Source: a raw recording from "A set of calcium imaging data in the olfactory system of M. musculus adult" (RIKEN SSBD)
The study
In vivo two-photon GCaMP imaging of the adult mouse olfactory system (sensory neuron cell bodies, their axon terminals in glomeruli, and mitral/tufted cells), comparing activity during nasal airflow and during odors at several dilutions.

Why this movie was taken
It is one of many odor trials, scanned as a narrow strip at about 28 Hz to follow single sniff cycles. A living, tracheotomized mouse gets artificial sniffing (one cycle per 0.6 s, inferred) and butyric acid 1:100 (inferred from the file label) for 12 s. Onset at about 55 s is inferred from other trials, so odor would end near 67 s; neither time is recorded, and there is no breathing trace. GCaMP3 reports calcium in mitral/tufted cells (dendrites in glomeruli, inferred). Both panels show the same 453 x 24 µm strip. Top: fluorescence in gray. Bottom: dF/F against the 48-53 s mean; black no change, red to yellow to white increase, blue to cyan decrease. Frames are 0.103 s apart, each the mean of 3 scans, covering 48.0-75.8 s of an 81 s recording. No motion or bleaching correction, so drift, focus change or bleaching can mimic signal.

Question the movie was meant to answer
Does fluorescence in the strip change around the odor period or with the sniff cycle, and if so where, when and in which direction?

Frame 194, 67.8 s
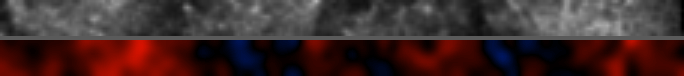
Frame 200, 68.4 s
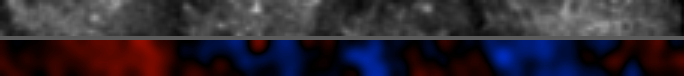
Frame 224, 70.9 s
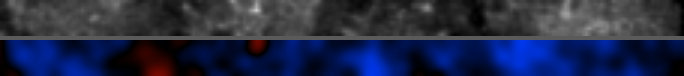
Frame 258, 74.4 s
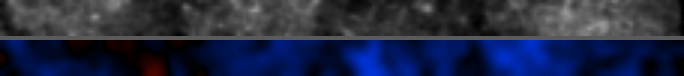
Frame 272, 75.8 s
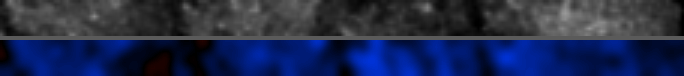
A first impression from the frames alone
After odor, the most strongly excited glomerulus loses its airflow rhythm while its neighbours keep theirs. Seen: before odor all four patches pulse together about every 0.6 s, and the central dendrites swing by about 4%. From about 68.2 s the first patch pulses on schedule, with weaker pulses in the second and end patches, but the central dendrites vary by only about 1% and do not recover by 75.8 s. Earlier notes report the same loss in other trials of this field. Known: many sensory neurons respond to both airflow and odor, and transduction adapts. Inference: strong butyric acid drive may leave those axons unable to report airflow for many seconds, so one odor pulse would erase a glomerulus's airflow channel. Inhibition of the axon terminals or tufts is the main alternative. Tissue movement would hardly spare one glomerulus.

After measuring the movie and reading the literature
Strong odor silences one glomerulus's breathing rhythm afterwards
In four of four trials in one mouse field, the olfactory-bulb glomerulus with the largest relative response to 12 seconds of butyric acid kept only about a fifth of its sniff-by-sniff rhythm for at least 8 seconds afterwards, while two nearby regions kept about 80% and a third about half; the cause is untested.

What could not be tested comes first: no blank, other dilution, axon-terminal recording, other field or other animal was available. The result is four trials of one field, and its cause is open.

Before odor, every patch of the strip brightens and dims together once per 0.6 s, the inferred artificial-sniff cycle. Butyric acid excites all patches; the central glomerulus has the largest relative rise of the four, though in absolute terms it barely exceeds the end patch. It follows each sniff throughout, with swings 2.4 to 3.3 times its pre-odor size. When odor ends near 67 s, its rhythm collapses within one to two seconds. After 69 s it keeps 0.17, 0.31, 0.15 and 0.21 of its former amplitude in trials 8, 7, 6 and 9, the lowest of the measured regions in 4 of 4. The first patch keeps 0.71-0.79, the second glomerulus 0.69-1.00, and the end patch only 0.42-0.56. The loss is not total, late amplitude slightly exceeds early in all four trials, and the glomerulus also dims 20-34% below its starting level.

Processing is an unlikely source. Averaging three scans trims a 1.67 Hz rhythm by only 5%, equally before and after odor. Saturation is negligible and sniff-locked in-plane motion is sub-pixel. The excerpt stops at 75.8 s, so the duration is only a lower bound. Axial movement was not measured, but neighbours on the same scan lines stay rhythmic. Low calcium on the indicator's toe is also unlikely to be the main cause: at 68.0-69.85 s the glomerulus is still at 0.79-0.96 of its starting brightness, yet its rhythm is already 0.10-0.19, while the dimmer or equally dim left end patch keeps 0.41-0.56. Indicator decay limits this test.

The favoured cause is adapted sensory input (about 50%), with inhibition or after-hyperpolarisation close behind (about 37%). Several measurements do not favour adaptation by drive: sniff-following was strong to the last odor cycle; a dim strip with equal late-odor dF/F keeps 0.64, and spillover explains only part of its rhythm; rhythm loss relates weakly to odor drive across tiles; and the end patch, with nearly the same dF, loses only half.

The nearest paper I opened, PMC4585128, shows glomerular habituation to prolonged odor through reduced peripheral input, and PMC8059884 ties suppressed M/T calcium to suppressed glutamate. What remains is the selective post-odor loss of an airflow rhythm. I found no report of it in the passages read, but the likely source paper, Iwata et al. 2017, could not be read and may plot it.

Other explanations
1) Bulbar inhibition or after-hyperpolarisation of tufts or terminals: ~37%. For: immediate onset, dimming below baseline. Against: must hold >=8 s almost unchanged; PMC8059884 found little evidence for M/T suppression without loss of glutamate input, although reduced glutamate could itself come from GABA-B action on terminals. Needs terminal imaging or GABA blockade; cannot be run here.
2) Indicator toe: low calcium hides a preserved rhythm: ~6% as main cause. Against: at 68.0-69.85 s C is still at 0.88, 0.96, 0.79, 0.94 of its pre brightness, yet its rhythm is already 0.11, 0.19, 0.10, 0.12; the left end patch in that window is dimmer or equal (0.77-0.82) with 0.41-0.56. Caveat: slow decay of the indicator may keep F up after spiking stops.
3) Motion, focus change, bleaching: ~4%. Small sniff motion, 4 of 4 repeat, neighbours on the same scan lines rhythmic. Axial shift is not measured directly, and C shows small net post-odor in-plane shifts of up to ~0.9 px.
4) Spillover as source of C's pre-odor rhythm: ~1%; it is strongest on C's own dendrites and a spilled rhythm should persist.
5) Weaker airflow after odor: ~2%; could explain the general 20-25% fall in P1 and G2, not the selective loss.

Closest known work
Nearest opened: PMC4585128 (passages read). Same: glomerulus-level depression after prolonged odor in mouse M/T GCaMP, traced to reduced peripheral input. Differs: tests later odor pulses from 30-60 s on after a 30 s odor, responses ~70% at 1 min. Left as new: loss of the no-odor airflow rhythm, to about a fifth, immediately after odor, in one glomerulus more than its neighbours.
PMC8059884 (passages read): adaptation and suppression of glutamate input with matching M/T calcium; passages read concern the odor period.
PMC6597857 (passages read): artificial inhalation; clean-air responses in a minority of tufted cells, taken only from the last 10 inhalations between odors; no post-odor loss in passages read.
PMC7378796 (passages read): odor-free sniff-locking, cites Iwata 2017; no post-odor loss in passages read.
PMC3432043 (passages read): peripheral origin of respiration-related M/T rhythm.
PMC4672005 (passages read): M/T adaptation over successive odor sniffs; cites Patterson 2013 afterimage.
PMC3610170 (passages read): offset changes tied to sniff bursts in awake mice; sniffing here is artificial (inferred).
PMC9354957 (passages read): OSN imaging, method only.
Not openable: PMC4299258, PMC3761593. Lecoq 2009, cited in PMC8059884, not found by search.

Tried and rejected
Dose relation across 12-px tiles: weak and inconsistent (Spearman of ratio with odor dF -0.18 to -0.43; dF/F -0.18 to -0.54; baseline change +0.22 to +0.63; tiles not independent), so 'more drive, more loss' is not established. Indicator toe at matched brightness: argues against. Dim strip dismissed as spillover: not supported, neighbours explain only part of it. Motion as source of rhythm: rejected by in-plane registration. Total abolition: rejected. Broadband or harmonic escape: rejected. First motion script failed, rerun. Ten searches used (a check refused).

